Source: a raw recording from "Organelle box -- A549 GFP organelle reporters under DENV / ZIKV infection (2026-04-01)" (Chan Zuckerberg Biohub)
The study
Live A549 human lung adenocarcinoma cells, each well carrying one GFP-tagged organelle marker (SEC61B, TOMM20, EEA1 or CLTA), were imaged in 3D every 6 h on a spinning-disk confocal, in two replicate wells each of uninfected, dengue-virus-infected and Zika-virus-infected cells.

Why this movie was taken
It is one of 18 dengue fields with the CLTA marker (wells D3, D4), part of a collection that allows comparison with Zika and uninfected fields; it was not chosen for what it shows. This field is from well D3. Left: GFP-CLTA, a marker for clathrin-coated vesicles, as a maximum projection that may not span the cells' whole depth, shown with gamma 0.7; the brightest parts can saturate. Right: one plane of label-free phase, reconstructed from brightfield. Scale 0.352 µm per pixel, about 210 µm across each panel. Only 4 frames, at 0, 6, 12 and 18 h after the first; filming began a few hours after virus was added, exact delay and dose not given. No channel reports which cells are infected. Cells can move, divide or detach unseen between frames. Bleaching, drift and focus were not corrected.

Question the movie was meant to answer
In a well given dengue virus, do the clathrin marker's distribution and brightness, and the cells' shape and number, change over 18 h, and if so how?

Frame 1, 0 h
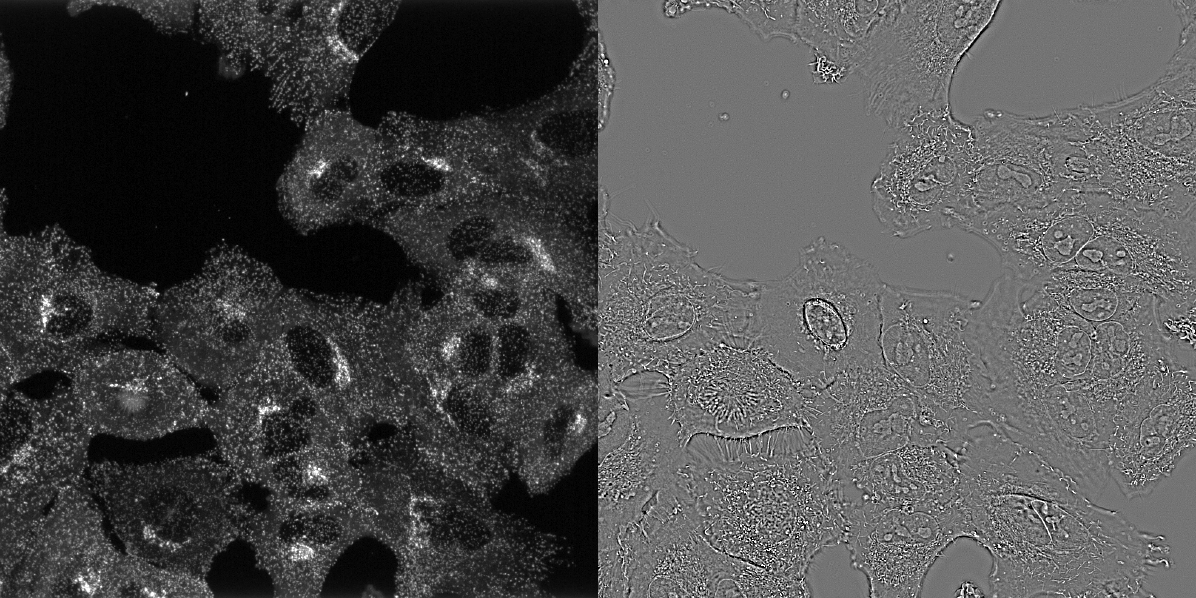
These A549 lung carcinoma cells form a spread, patchy epithelial sheet, and GFP-CLTA labels their clathrin light chain. Clathrin triskelia cycle between a soluble cytosolic pool and coats that bud vesicles from the plasma membrane, the trans-Golgi network and endosomes. In other work, dengue virus commonly enters by clathrin-mediated endocytosis [PMC2592694], replicates on ER membranes and leaves through the Golgi. The experiment asks whether infection alters this machinery, or the cells themselves, over 18 h.

At this first time point, a few hours after virus was added, clathrin looks ordinarily organised. Fine puncta, probably mostly coated pits and vesicles, cover the cells out to their free edges, and brighter clusters beside many nuclei probably mark trans-Golgi and endosomal coats. The haze between puncta fits unassembled clathrin, while nuclei largely exclude the marker.

Most cells are flat and attached, with lamella-like margins facing open gaps. Three differ. One has a compact nucleus with an unusually sharp phase outline. Another has no bounded nucleus but a smooth clathrin aster about 9 µm wide, with rod-like elements radiating from it in phase; this is probably an early mitotic spindle, seen end-on or with a single pole, although an interphase aster is possible. Just across a slit-like gap, a cell with about half its neighbours' GFP-CLTA also lacks a clear nuclear outline in phase, and may be entering division. None of these identifies infection, and most entry may already be over.

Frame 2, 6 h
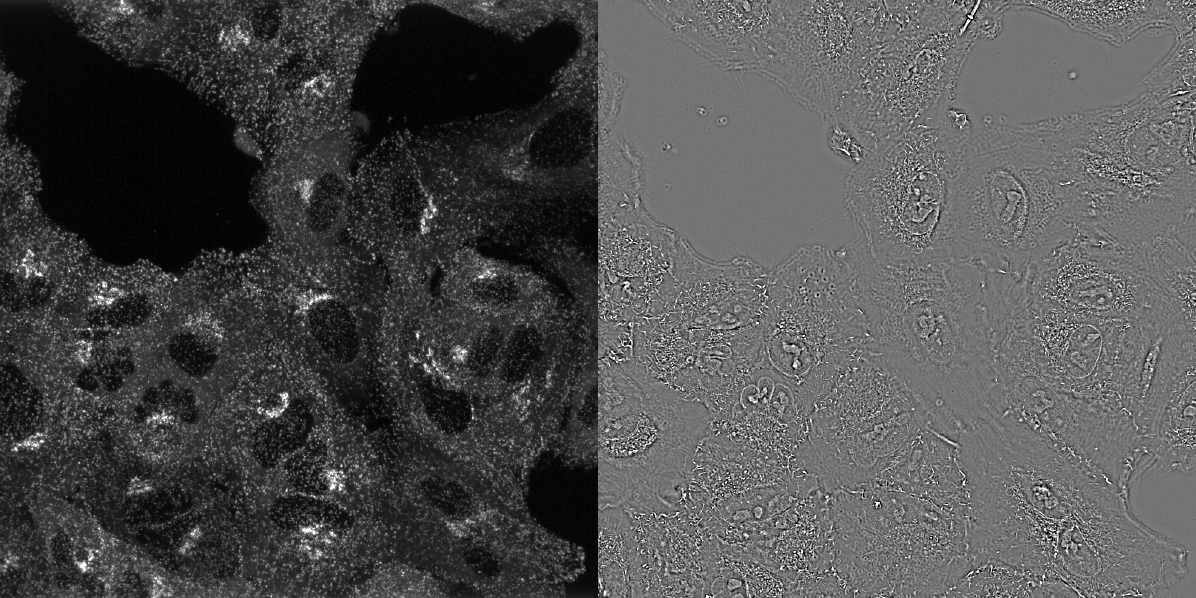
The sheet is closing its gaps, and some of its cells have divided. Cells have spread or crawled into the open space, raising their cover from about 70% to 80% of the field: the bay below the projecting cell is covered, the narrow neck above it has broadened, and most small gaps lower in the sheet are gone. Spreading, migration and growth could all contribute, and 6 h steps cannot separate them.

Where one weakly labelled cell lay, two nuclei now sit side by side with a clathrin cluster on each outer flank, in cytoplasm still dimmer than its neighbours. The shared low GFP-CLTA level marks them as probable daughters of that cell. Just above, where the cell with the clathrin aster lay, two neighbouring cells have deeply lobed nuclei, in one of them lobes with separate phase outlines and nucleoli. This would fit an irregular mitotic exit by the aster cell, but its descent was not filmed, and A549 nuclei can be lobed for other reasons. The compact nucleus is no longer recognisable.

Clathrin keeps its two-part organisation. Puncta reach the new margins, so coats probably continue to form as cells spread. Juxtanuclear clusters persist, some ribbon- or ring-like, as strong relative to nearby cytoplasm as before. Median clathrin signal is nearly unchanged. The cells show no mass rounding or loss, so any infection has not visibly disrupted them; early infection or few infected cells would look the same.

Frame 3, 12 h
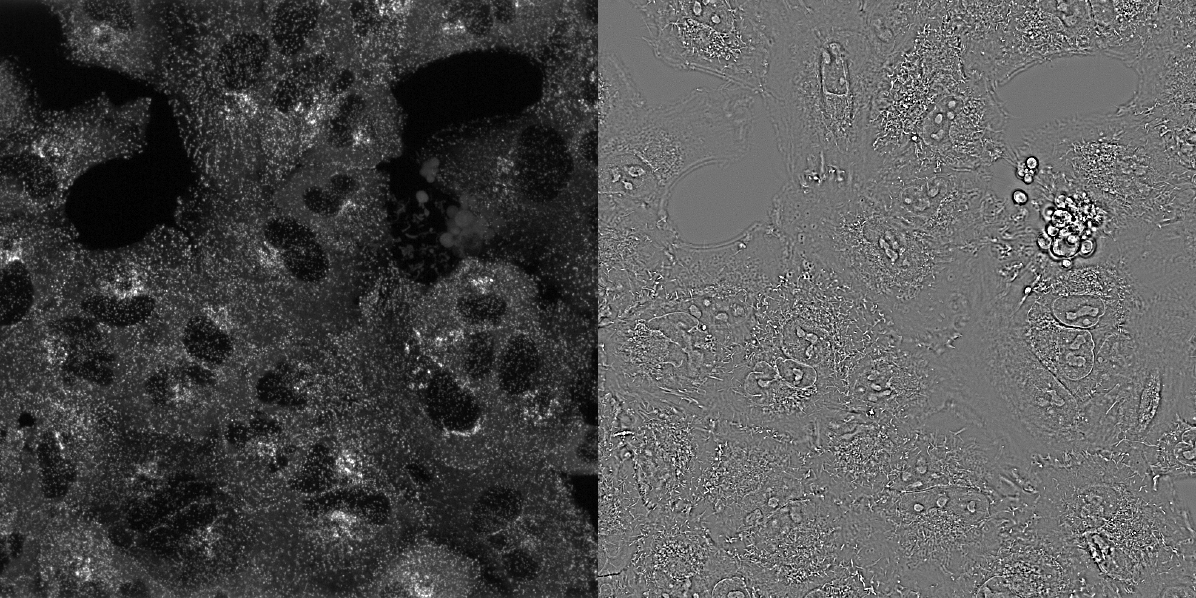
Cells keep closing the sheet, now covering about 91% of the field, while at least one beside the upper right gap has probably died. A broad lamella has entered the large left gap, and the cells on its other side have advanced too, cutting that gap from about 5,200 to 2,100 µm². The upper and lower right gaps have also shrunk. Puncta reach these new margins, and along one they line up in short rows, perhaps following actin bundles, so coats probably still form in migrating cells.

Below the upper right gap, a cluster of refractile round bodies now lies near where a flat cell had its nucleus and clathrin ribbon at 6 h. Much of that cell's ground is bare again apart from worm-like GFP-CLTA remnants, probably membrane left attached as it rounded up, which makes death in place more likely than a corpse drifting in. GFP-CLTA in the rounded fragments is smooth and dim, with few puncta. This fits apoptotic fragmentation, but does not show that dengue caused it.

Elsewhere many juxtanuclear clusters look looser or fainter, though some remain compact. The strongest clusters fall by about 13% relative to nearby cytoplasm while the median clathrin signal is unchanged, so the marker has not simply dimmed. Less coat on the trans-Golgi, dispersal of those membranes, or focus, since puncta also lose some contrast, could explain this. Neighbours remain spread, with no mass loss.

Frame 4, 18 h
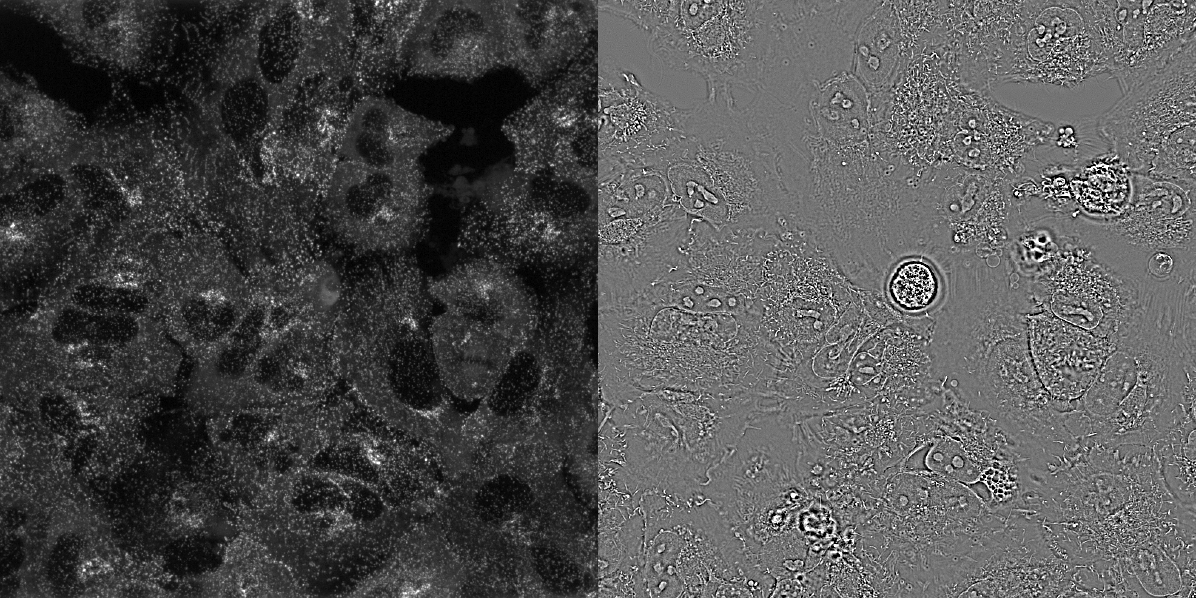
A cell in the group on the right has entered metaphase, while others round up or die. At 12 h this cell had a nucleus with nucleoli; now, wedged between its neighbours' nuclei, it has no nucleus but a dark bar about 13 µm long where GFP-CLTA falls to half, flanked on both sides by smooth clathrin haze. The bar fits chromosomes aligned on a metaphase plate and the haze clathrin on the two half-spindles; in other cells clathrin moves to the mitotic spindle and stabilises its kinetochore fibres [PMC3702553]. Its sharp outline fits mitotic rounding, so at least this cell still cycles.

The sheet has sealed most of the large left gap with punctate cytoplasm, leaving openings at the upper left and around the corpse, and narrow dark seams have opened between some lower cells, perhaps from slight retraction. A granular sphere about 16 µm wide sits where cells were flat; its GFP-CLTA is smooth with almost no puncta, so it could be dying, mitotic or loosely attached, partly outside the imaged depth. A second refractile cluster low in the sheet suggests another death. At the first corpse, fragments now surround a granular rounded body, either its remains or another rounding cell. Another cell has a foam of vacuole-like compartments beside its nucleus.

Elsewhere puncta persist. Some juxtanuclear clusters are compact, but overall they remain as weak relative to nearby cytoplasm as at 12 h, with no recovery. No channel ties any of this to dengue.

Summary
Clathrin triskelia exchange between a soluble cytosolic pool and coats that gather cargo into vesicles at the plasma membrane, trans-Golgi network and endosomes; in mitosis clathrin also binds the spindle. Here, GFP-CLTA shows cytosolic haze, scattered puncta and juxtanuclear clusters, probably mostly trans-Golgi and endosomal coats. Dengue commonly enters by clathrin-mediated endocytosis in other work [PMC2592694], but much entry may have preceded filming.

At 0 h, mostly flat cells surround wide gaps, and one holds a clathrin aster that is probably a spindle. By 6 h cells have covered much of the open space, and a weakly labelled cell has probably divided into two equally dim daughters. By 12 h the large left gap has narrowed, and a refractile cluster beside membrane remnants marks at least one probable death. By 18 h most of the left gap is sealed, one cell is in metaphase, and narrow seams, a rounded cell and a second refractile cluster have appeared. Most remaining cells stay spread and punctate. Many juxtanuclear clusters look looser or fainter at 12 and 18 h, although compact ones persist.

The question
The movie answers the descriptive question largely, but not whether dengue caused the changes. Cells cover 70, 80, 91 and 94% of the field at the four times. Division continues, with sporadic rounding and probable death from 12 h; net cell number is uncertain. Clathrin stays punctate, and median signal falls only about 9% in 18 h. Its strongest juxtanuclear clusters hold at 6 h, then drop by about 13% relative to nearby cytoplasm at 12 h and stay low.

Three uninfected fields from two wells also close gaps, contain rounded cells and lose 8 to 14% of median signal, so those changes need no virus. Their clusters weaken less over 18 h (0 to 8%, against 12 to 16% in this and two other dengue fields, one from the second well and sparse). This suggests a difference linked to the dengue wells, but few fields were compared, fields of one well are not independent, and focus was uncontrolled. A per-cell infection label and replicate counts are needed.

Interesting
1. At 0 h, one cell has a single clathrin aster with radiating rod-like elements and no bounded nucleus; at 6 h two cells with deeply lobed nuclei occupy its place. Clathrin stabilises kinetochore fibres in other mitotic cells [PMC3702553], so this may be a spindle, perhaps monopolar, followed by irregular mitotic exit. Confidence is moderate for mitosis and low for the link. DNA and tubulin dyes with minute-scale imaging would test it.

2. Juxtanuclear clusters loosen between 6 and 12 h, more than in the uninfected fields examined. Dengue and Zika disperse a Golgi marker in other cells [PMC8648732], so infection could spread trans-Golgi membranes or reduce their coats. Confidence is moderate for the change and low for the cause. Full-depth imaging with TGN46, dengue NS3 or E staining, and density-matched uninfected wells would test this.

3. At 18 h, a cell that had a nucleus at 12 h shows a metaphase plate between clathrin-bearing half-spindles, so cells in this dengue well still enter mitosis. Confidence is high for metaphase; whether this cell is infected is unknown. Staining for E or NS3 with a DNA dye would show whether infected cells divide.

